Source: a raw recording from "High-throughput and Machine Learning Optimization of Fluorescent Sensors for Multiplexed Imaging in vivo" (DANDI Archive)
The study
The project optimizes fluorescent sensors and asks how well they report neuronal activity in living mice. Neurons in primary visual cortex express one green or red calcium indicator and are filmed by two-photon microscopy, during spontaneous activity (green) or drifting-grating stimulation (red).

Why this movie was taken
It is one of many fields recorded to evaluate the sensors, not chosen for what it shows. Mouse C01 (labelled Control, age P90, sex not given), imaging site 2, field 1, 100 µm deep, expresses jRGECO1a, a red indicator that brightens as calcium rises with firing. Excitation was 1100 nm. Left: fluorescence in gray, fixed contrast. Right: dF/F of the same field against each pixel's 25th percentile in this clip, lightly smoothed, from -9.3% (black) to +112.6% (white); fine flickering grain is noise. The 150 frames cover 0 to 59.6 s, about 0.4 s apart, each averaging 12 raw frames (30 Hz), so faster events are blurred. This excerpt is raw frames 1946-3745 of 9640. Grating times and directions are not in the file. Scale is unknown, motion and bleaching are uncorrected, and orientation may be rotated or mirrored.

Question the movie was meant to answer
Does jRGECO1a fluorescence change in this field during the visual stimulation session, and if so where, when and by how much?

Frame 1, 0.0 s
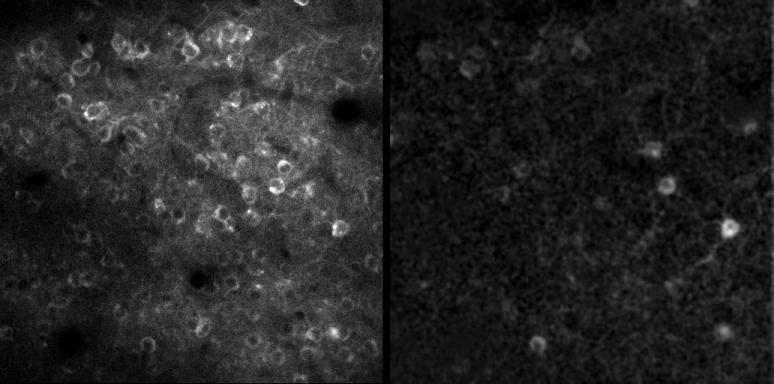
At 100 µm depth these are probably upper layer 2/3 neurons of mouse visual cortex, packed among a felt of dendrites and axons. Many somata appear as rings because jRGECO1a fills the thin cytoplasm and is largely excluded from the nucleus; fine processes give the diffuse glow between them, and the unlabelled dark round gaps are probably blood vessels. When a neuron fires, voltage-gated channels admit calcium, which binds the sensor's calmodulin domain and makes its mApple-derived fluorophore brighter; pumps and buffers then clear the calcium. In mouse V1, many such cells prefer particular grating directions, so drifting gratings should recruit different subsets over time. The recording asks whether the sensor reports this.

At the start, activity is sparse. One neuron on the right side of the field stands well above its own baseline, and a thin process running from its soma, probably a dendrite, is raised too, so calcium is elevated beyond the cell body. About half a dozen other somata are moderately raised, while the close-up holds only faint ones and most labelled cells sit near baseline. A bright resting ring therefore does not mean an active cell: it also reflects expression level. Whether these signals are rising or decaying, or tied to a grating, cannot be told yet.

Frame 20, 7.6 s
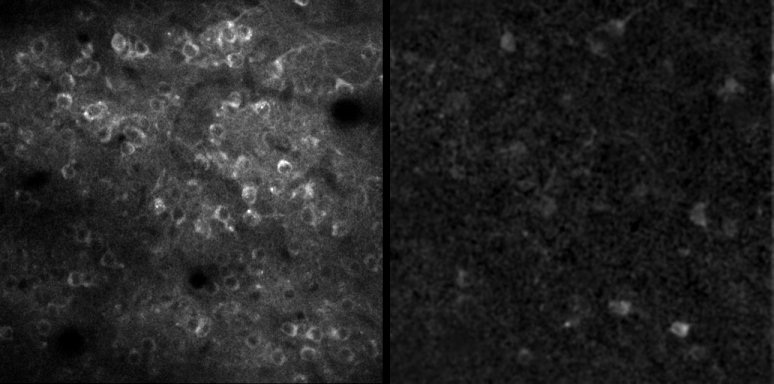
Different neurons take turns firing, and the strongest event is beside the large vessel. The neuron on the right that opened the clip falls close to baseline by 1.2 s and is modestly raised again at 4.0 s, so its opening signal was the tail or peak of a brief transient. Near the vessel, a branched arbor without a clear soma brightens at 1.2 s and dims by 2.0 s. From 2.8 s a soma-like body with thick dendrites lights up over it, reaches the top of the dF/F scale at 3.2 s and is nearly gone by 5.2 s, as expected for a spike burst invading the dendrites.

A small lower-left soma fires strongly at 1.2 s and again at 3.2 s, roughly doubling its baseline each time. In mid-field, one soma peaks at 1.6 and 2.8 s, then a neighbour with short processes is bright at 4.0 s, peaks again at 6.0 s and has dimmed by 7.6 s, probably through repeated firing.

One soma near the top is active at 1.2 s and again around 6.4 s. Such recurrence could follow a grating, but the timing is unknown. Because neighbours stay dark while single cells light up, whole-field motion is an unlikely cause. By 7.6 s activity is sparse, led by two somata in the lower right.

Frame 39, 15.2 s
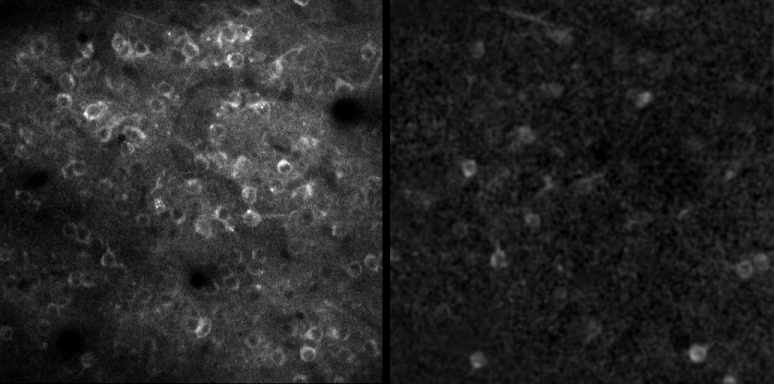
Around 9.6 to 10.0 s many neurons become active together, unlike the earlier one-by-one firing. After a single soma with a process leads at 8.8 s, a long curved process and a right-edge soma peak at 9.6 s, and by 10.0 s about a dozen somata and several dendrite-like processes are raised. The strongest is a neuron near the top, at about +80% with thick dendrites. Shared visual drive or a brief arousal change could recruit them; the missing grating times prevent a choice.

The group then disperses, since most processes fade by 10.8 s. One triangular neuron, probably pyramidal, dims to near baseline by 10.8 s and then brightens again at 11.2 s to about +50%, with calcium raised in two processes and its nucleus still dark, so it probably fired a second burst. A multipolar mid-field soma fires with its processes at 10.4 s and again at 12.0 s.

A neighbour with one straight process rises from 11.2 s, peaks at 12.0 s and is still raised at 12.8 s. A pyramidal-shaped neuron follows at 14.0 s, fading by 15.2 s. A soma and process beside the large vessel are also raised at 12.8 s.

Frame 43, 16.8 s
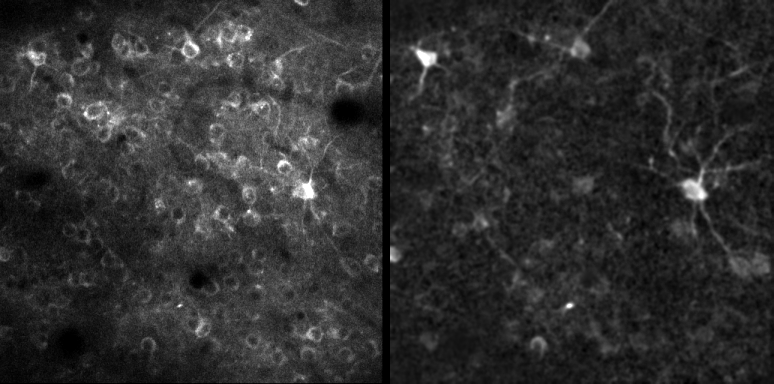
Several neurons fire strongly in quick succession, and their calcium signals extend well into their dendrites. At 15.6 s a mid-field neuron brightens in its soma and about five radiating processes. By 16.0 s most of these processes have faded, while the soma declines more slowly and is still faintly raised at 16.8 s. Thin dendrites probably clear calcium faster because they have more membrane per volume.

A neuron near the top peaks with its processes around 16.4 s. One at upper left climbs from 16.0 to 16.8 s, probably through continued spiking. A lower ring-shaped soma, its nucleus dark, peaks at 16.4 s and quickly dims. At 16.8 s a multipolar-looking neuron on the right rises within one frame to near the top of the dF/F scale, roughly double its baseline, along with many dendrites. Such soma-plus-dendrite signals fit back-propagating spikes, though synaptic entry may add. A bright isolated spot could be a local dendritic or axonal signal. Shared grating drive is possible but untestable here.

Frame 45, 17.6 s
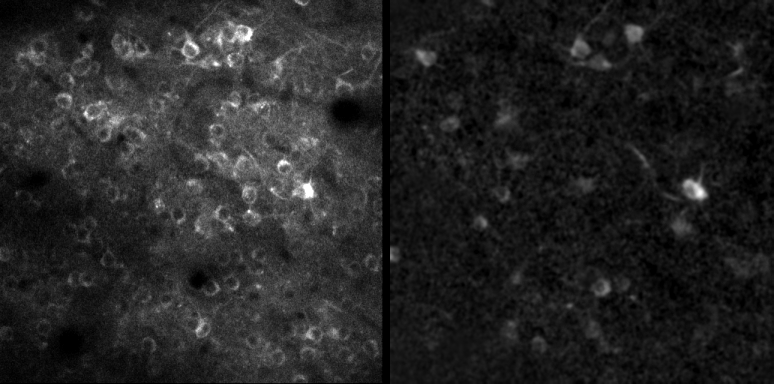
The burst is subsiding: calcium drops first in the dendrites, while somata hold it longer and a few other neurons take over at lower amplitude. The strongly active neuron on the right is at its peak at 17.2 s, with its dendrites still as bright as at 16.8 s. Between 17.2 and 17.6 s the dendrites lose about two-thirds of their signal, but the soma falls only slightly, from above +110% to about +94%, and remains the brightest in the field. This supports faster clearance in thin processes, although continued somatic spiking could also contribute. In mouse V1, jRGECO1a itself halves in about 0.4 s after stimulation ends [PMC4846379], so a soma this bright has probably just stopped firing or is still firing. One curved segment nearby stays visible at 17.6 s and may belong to another cell.

The upper-left neuron dims steadily and its descending process fades. A small round soma in the left half peaks at 17.2 s and then declines, while a neuron near the top brightens from 17.2 to 17.6 s as its neighbour, active since 16.4 s, declines. The isolated bright spot is nearly gone by 17.2 s, so it was brief. The diffuse signal also falls within one frame, from about +10% to near baseline, probably through less summed activity in axons and dendrites, though this is faster than the sensor usually decays.

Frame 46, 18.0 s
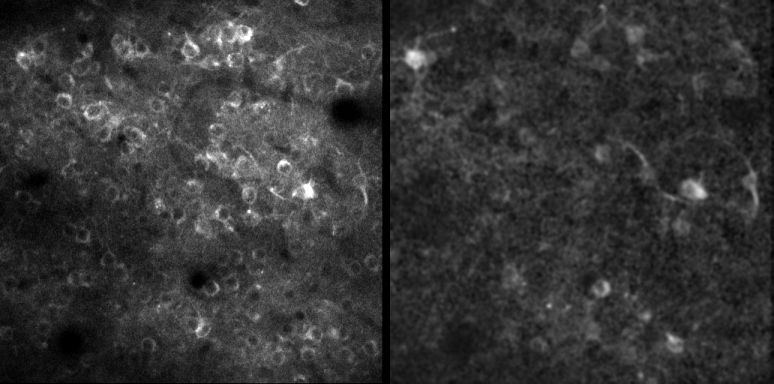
Activity passes to new cells while the diffuse signal between somata rises broadly. In the upper left, the fading neuron gives way to a close neighbour, whose soma and two processes are now bright. Near the right edge, a small soma and its long curved process also appear within one frame, and lower-right somata brighten. Meanwhile the strongly active neuron's soma keeps declining and the group near the top dims, consistent with calcium clearance.

The diffuse rise, to about +12%, reverses the earlier fall and is similar across the whole field, so it probably reflects summed axonal and dendritic activity. In mouse V1 such neuropil signals are coherent across the cortical surface and driven by moving gratings [PMC5519560]. Two vessels stay dark, and resting outlines keep their place and sharpness, so calcium rather than a focus change best explains the new signals. The curved process beside the strong neuron brightens while that soma fades. It was also lit near 9.6 s when that soma was at baseline, so it probably belongs to another cell. Shared visual or arousal drive remains possible but untestable.

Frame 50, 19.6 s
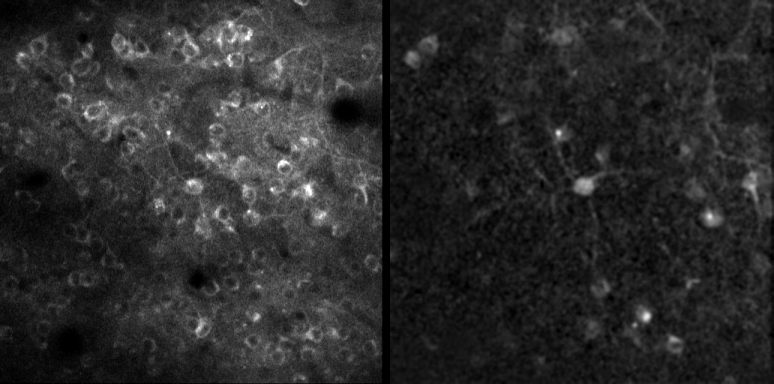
A second group burst peaks around 18.4 to 18.8 s and then hands over to a single neuron. At 18.4 s the upper-left soma climbs to the top of the dF/F scale, three lower-right somata brighten, and branched processes light up near the top. The right-edge cell also jumps to near the top of the scale and declines over the next second and a half, which is a clear spike-burst transient. The diffuse signal is near its highest too, at about +14%.

Most of these cells then decline over about a second, as expected when calcium is pumped out and unbinds from the sensor. Other cells join late. The upper-left cell's ring-shaped neighbour is clear by 18.8 s, and a soma below the formerly strong neuron climbs until 19.2 to 19.6 s, probably through continued spiking.

At 19.6 s a multipolar-looking mid-field neuron brightens within one frame along with several radiating dendrites, while the diffuse signal is lower. That selective rise fits its own spikes invading its dendrites. One dendrite runs toward a compact bright spot active since 18.4 s, but nothing shows they are connected.

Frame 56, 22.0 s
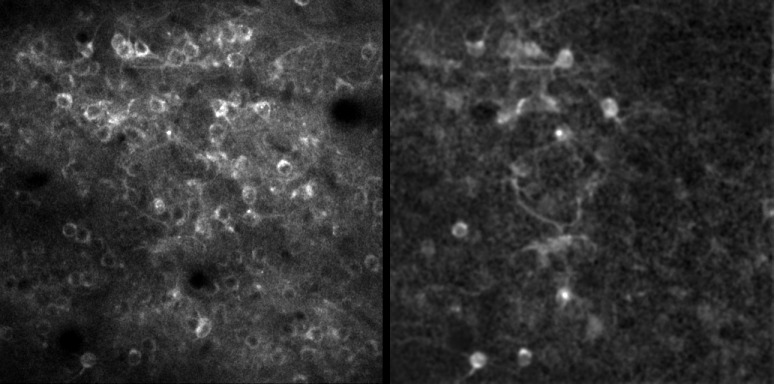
Activity falls to a lull and then returns in a different set of neurons, mostly on one side of the field. The mid-field neuron's dendrites fade by 20.0 s and its soma over the next second. At 20.4 s a short curved process beside it is bright, at about +55%, while that soma is dim and falling, and it weakens by 20.8 s. That fits a local dendritic calcium event, or simply another cell's process. The compact spot brightens again at 22.0 s without that neuron, so the two are probably separate.

A soma near the top peaks around 20.8 s, and one at the bottom climbs from 21.2 to 21.6 s, probably through its own spiking. From 21.6 s many processes, and by 22.0 s several somata, rise together in the left half, where the diffuse signal is almost twice that on the right. Resting cells among them, including one next to the brightest soma, keep their outlines and stay at baseline, so this is probably genuine clustered firing rather than a focus change. Nearby cells may share input, but without grating times the drive cannot be named.

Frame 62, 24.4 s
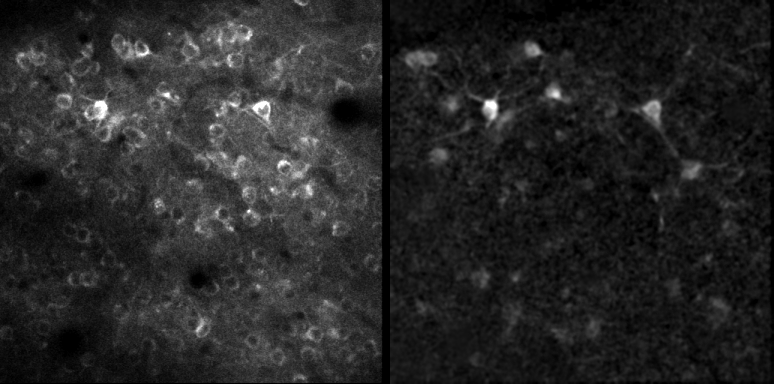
The clustered burst in the left half continues for about two seconds, with neurons joining and leaving in overlapping sequence, and the strongest signals reach into dendrites. One soma near the top hits the top of the dF/F scale at 22.4 s and stays near it through 23.6 s, probably through repeated spiking. Its neighbour and a neuron below it peak at 22.8 s together with a sharply bent process between them; the neighbour then loses about a third of its signal in one frame. By 23.6 s a third soma below them and a round one to the left are at similar height.

At 24.0 s an upper-left neuron jumps within one frame to near the top of the scale, along with several radiating dendrites. These dim by 24.4 s while its soma stays bright, repeating the earlier faster dendritic decline. A triangular, probably pyramidal, neuron stays raised from 23.2 s, and a soma below it joins at 24.4 s; the process between them does not prove a connection.

The curved process seen at 22.0 s largely vanishes by 22.4 s, and many lower-right processes appear briefly at 23.2 s, each fitting a short calcium transient. The diffuse signal then falls, probably as axons and dendrites quiet.

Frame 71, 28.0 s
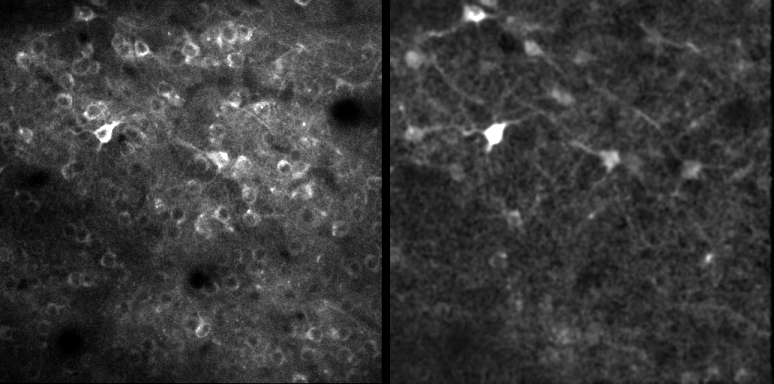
A lull gives way to renewed firing, led by a neuron just below the earlier upper-left one. That earlier cell loses its dendritic signal by 24.8 s and its somatic signal by about 26.4 s, while the triangular neuron dims by 25.6 s and is modestly raised again at 26.4 s, probably through another spike or two. At 25.6 s branched processes beside the large vessel brighten without the neighbouring vessel-side soma that fired at 3.2 s, resembling the arbor seen at 1.2 s, then fade in stages. A compact structure builds from 26.4 to 27.2 s and may be a small soma or a process crossing the plane.

Between 27.2 and 28.0 s the new leader reaches the top of the dF/F scale, with calcium raised in several dendrites and its nucleus still dark, as expected for a spike burst. Another mid-field neuron, already faint at 27.2 s, and a top-edge neuron active since 25.6 s also climb, the latter to near the ceiling. The diffuse signal rises to about +15%, equally on both sides of the field. The triangular cell loses contrast because its own calcium has decayed while the haze around it rises; outlines elsewhere stay sharp, so this synchrony is probably real.

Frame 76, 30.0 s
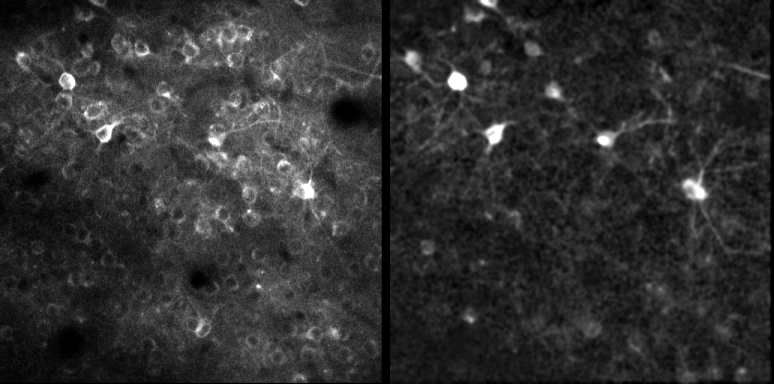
Firing passes from the leading neuron to a series of others, and ends with several strongly active at once. The leader loses most of its dendritic signal by 28.8 s and dims a little by 29.2 s, but its soma and stubby lower process brighten again by 30.0 s, probably from renewed spiking during calcium clearance. A top-edge neuron stays near the display ceiling from 28.4 to 29.2 s and then declines. A soma near the top peaks at 28.4 s and one below it at 28.8 s, when a process spans the gap to the leader without proving a connection.

In mid-field, a compact soma with a long curved process builds from 28.4 to 30.0 s, probably through continued spiking. A larger neuron beside it, bright at 28.0 s, declines over the following second, as expected when firing stops.

Two upper-left somata are bright by 29.6 s; the rounder one climbs to the ceiling as thin dendrites appear. At 30.0 s a right-side neuron, rising since 29.2 s, jumps with several radiating dendrites, while the diffuse signal is falling. That selectivity favours spike bursts with back-propagation.

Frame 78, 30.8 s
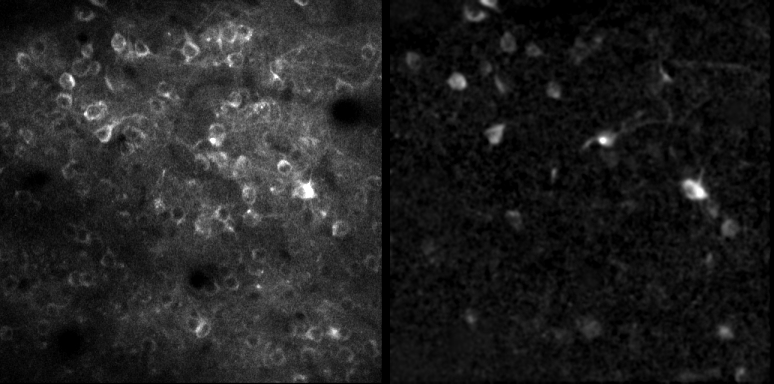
The group burst ends, and calcium again falls faster in dendrites than in somata. The rounder upper-left neuron loses nearly all its dendritic signal by 30.4 s, while its soma stays near the ceiling and then drops by about half by 30.8 s. The former leader follows a similar course, as expected when spiking stops and pumps clear the calcium. The right-side neuron instead stays near the top of the dF/F scale even as its dendrites fade, lower ones first, so its soma probably receives further spikes or simply clears more slowly. Clipping at the display ceiling also hides any early fall in these somata.

Below it, a soma faint at 30.4 s is clearer at 30.8 s, and a lower-right soma is modestly raised. The compact mid-field soma stays bright while its long curved process weakens. A short process stands out on its opposite side at 30.8 s as the haze around it clears; resting outlines remain sharp, so it probably carries its own calcium signal. The diffuse signal falls below its usual level, probably through quieter axons and dendrites.

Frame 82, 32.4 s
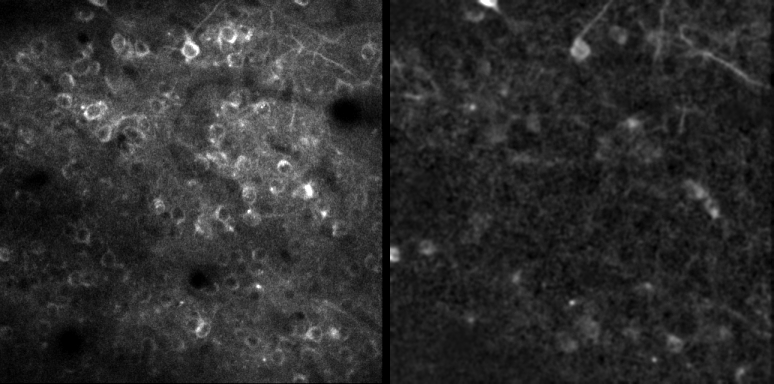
The previous group's calcium clears over about 1.5 s, and a few other neurons take over. The right-side neuron dims steadily after 30.8 s, with no renewed rise, which fits pumping and slow sensor unbinding after its burst. The former leader stays moderately raised through 31.6 s and then fades. The compact mid-field soma loses its long process by 31.2 s and dims more slowly itself. The soma below the right-side neuron instead peaks at 31.2 s and declines, probably after its own spikes.

A top-edge neuron, partly outside the field, brightens again from 31.2 s and is the strongest signal at 32.0 to 32.4 s, near the dF/F ceiling. At 32.0 s a small mid-field soma brightens with several thin radiating processes, which largely vanish by 32.4 s while the soma persists; this fits a brief back-propagating burst. A second neuron near the top also rises at 32.0 s and stays raised, its ascending process clearest at 32.4 s.

Branched processes near the large vessel and the diffuse signal rise too. Beside the right-side neuron a beaded body brightens, where a small soma was active at 18.8 to 19.6 s. Resting outlines stay sharp, so these signals probably reflect calcium.

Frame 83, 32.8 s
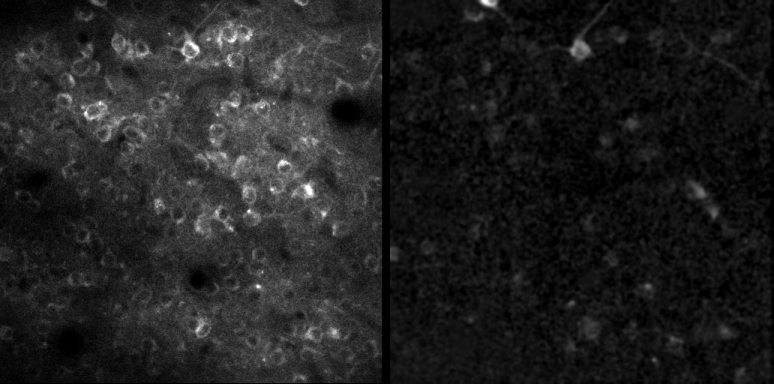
The population falls quiet within one frame, while a few neurons near the top stay active. The neuron that rose at 32.0 s keeps its soma and ascending process raised, and a thin side process is now visible to its left. Its soma holds nearly the same height above surroundings that darken, which fits continued spiking with calcium spreading into its dendrites. A top-edge neuron also stays strongly raised.

Elsewhere the branched processes near the large vessel mostly fade, the compact spot at upper left dims, and two somata at the left edge drop from clearly raised to faint, one from about +66% to +21%. That is close to, though somewhat faster than, the 0.4 s half-decay reported for jRGECO1a in V1 [PMC4846379], so brief events ending around 32.4 s could account for it. The diffuse signal falls from about +7% to just below its usual level, with the same drop everywhere in the field. Resting outlines keep the same sharpness before and after, so quieter axons and dendrites are a better explanation than movement. The beaded body at right only dims, as a real calcium transient would.

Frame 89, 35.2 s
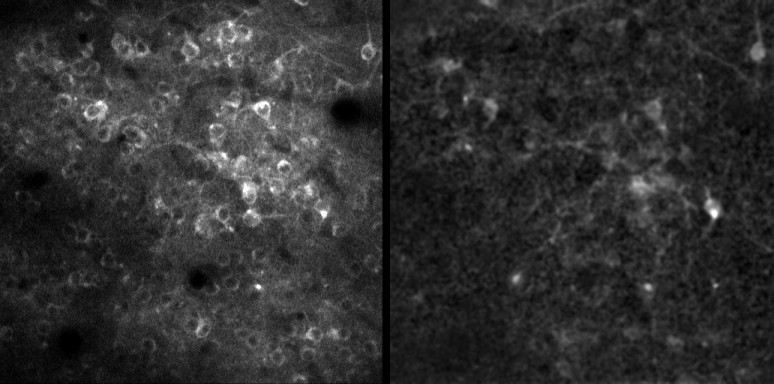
Firing moves from the top neuron through the mid-field to a multipolar-looking cell, which gives one of the clearest whole-arbor signals so far. The top neuron peaks with its ascending process at 33.2 s, then clears its calcium over about 2 s as its spiking stops. At 33.6 s a mid-field soma brightens with a straight process that is faint by 34.0 s; it is the neuron that fired at 12.0 s. A ring-shaped neighbour stays raised until 34.8 s, probably through repeated spikes.

At 34.8 s the multipolar cell and at least six radiating dendrites brighten within one frame against a low diffuse signal, which favours a back-propagating burst. By 35.2 s its soma is still bright, but its dendrites are hard to trace because the diffuse signal has risen to about +8%. Clearance probably contributes as well. A right-edge soma with an ascending process jumps to about +50% in the same frame, a selective rise that fits its own spikes.

The lower part of the beaded body brightens at 34.0 s and reaches nearly double its baseline at 35.2 s as a compact, soma-like structure, which is strong evidence for real calcium signals there.

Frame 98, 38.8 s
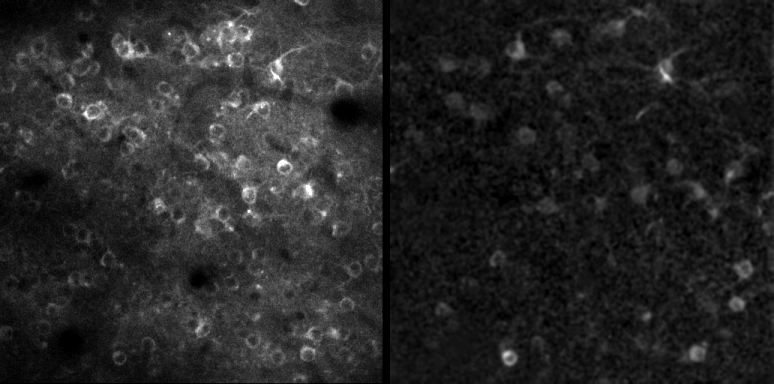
Strong firing passes through many neurons on the upper and right sides and then subsides into weak, scattered signals. At 35.6 s a second set of thick, curved processes lights up around the last multipolar soma on routes unlike the earlier dendrites, so another neuron is probably involved, and a right-edge soma peaks. At 36.0 s a neuron to the left of the large vessel is bright along with several branches, most of which fade by 36.4 s. This fits a back-propagating burst.

By 36.8 s an upper-left neuron jumps to about +75%, with calcium raised in its radiating dendrites and its nucleus dark; it fades by 37.6 s and fires again at 38.0 s. At 37.2 s the right-side neuron that led at 16.8 and 30.0 s reaches the top of the dF/F scale with its dendrites, and its soma clears over the next second. A top-edge neuron stays raised, peaking at 37.6 s, and a lower-right soma stays near double its baseline from 37.2 to 38.0 s, both probably through repeated spiking.

By 38.4 to 38.8 s many ring-shaped somata are modestly raised without dendrites, probably decaying or weakly active, since the tissue's sharpness is unchanged. A narrow bright streak remains at the vessel-side neuron and may be a local dendritic signal.

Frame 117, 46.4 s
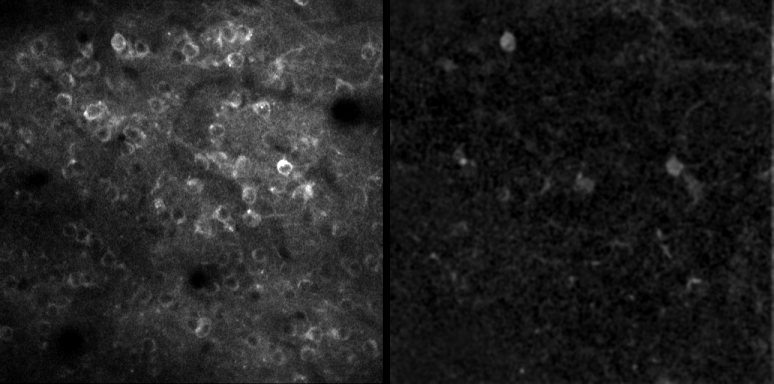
Firing concentrates in a few neurons and then largely subsides. A small left-edge soma is among the strongest, reaching the top of the dF/F scale at 39.6, 40.4 and 42.8 s, probably through three bursts. The right-side neuron fires with its dendrites at 39.6 s and fades by 40.4 s. At 41.2 to 42.0 s it is active again, together with the multipolar mid-field neuron and its dendrites and a right-edge neuron with a descending process.

From 42.8 s the right-side signal takes a different form: a triangular soma with its own long processes, bright through 44.8 s and faded by 46.4 s. The tissue stays in place and in focus, so this is probably a second, overlapping neuron taking over from the oval one rather than a change in view. Repeated spiking probably sustains it.

Near the top left, one soma hands over to a close neighbour by 40.4 s. That neighbour dims, then fires again at 44.0 and 45.6 s, and is still raised at 46.4 s. The right-side pair's ring-shaped neighbour, bright at rest, is modestly raised at 46.4 s. This succession does not prove a connection.

The vessel-side streak stays brightest at 39.2 s and returns at 44.0 s while its soma is weaker, so local calcium entry remains possible.

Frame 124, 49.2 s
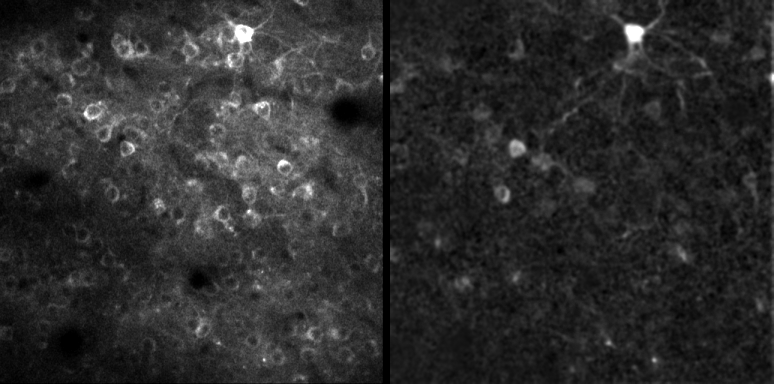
A brief group burst is followed by one neuron near the top firing very strongly. At 47.2 s the multipolar mid-field neuron and several dendrites brighten together with a triangular soma to its left, a ring-shaped soma already active at 46.8 s, and the neuron left of the large vessel with its branches. The mid-field soma peaks at 47.6 s, at about +90%. By 48.0 s most of the dendritic signal is gone while that soma is still bright, then declines through 49.2 s. Resting outlines keep their place and sharpness throughout, so the synchrony is probably real.

The triangular and ring-shaped somata fall by more than half by 48.0 s and brighten again by 48.8 s, probably from renewed spiking.

The top neuron builds from faint at 48.4 s to the top of the dF/F scale, at least double its baseline, at 49.2 s. Its long dendrites strengthen over the same frames, probably because calcium accumulates during a spike train; back-propagation itself takes only milliseconds. Most neighbours remain much dimmer, which favours real firing over movement.

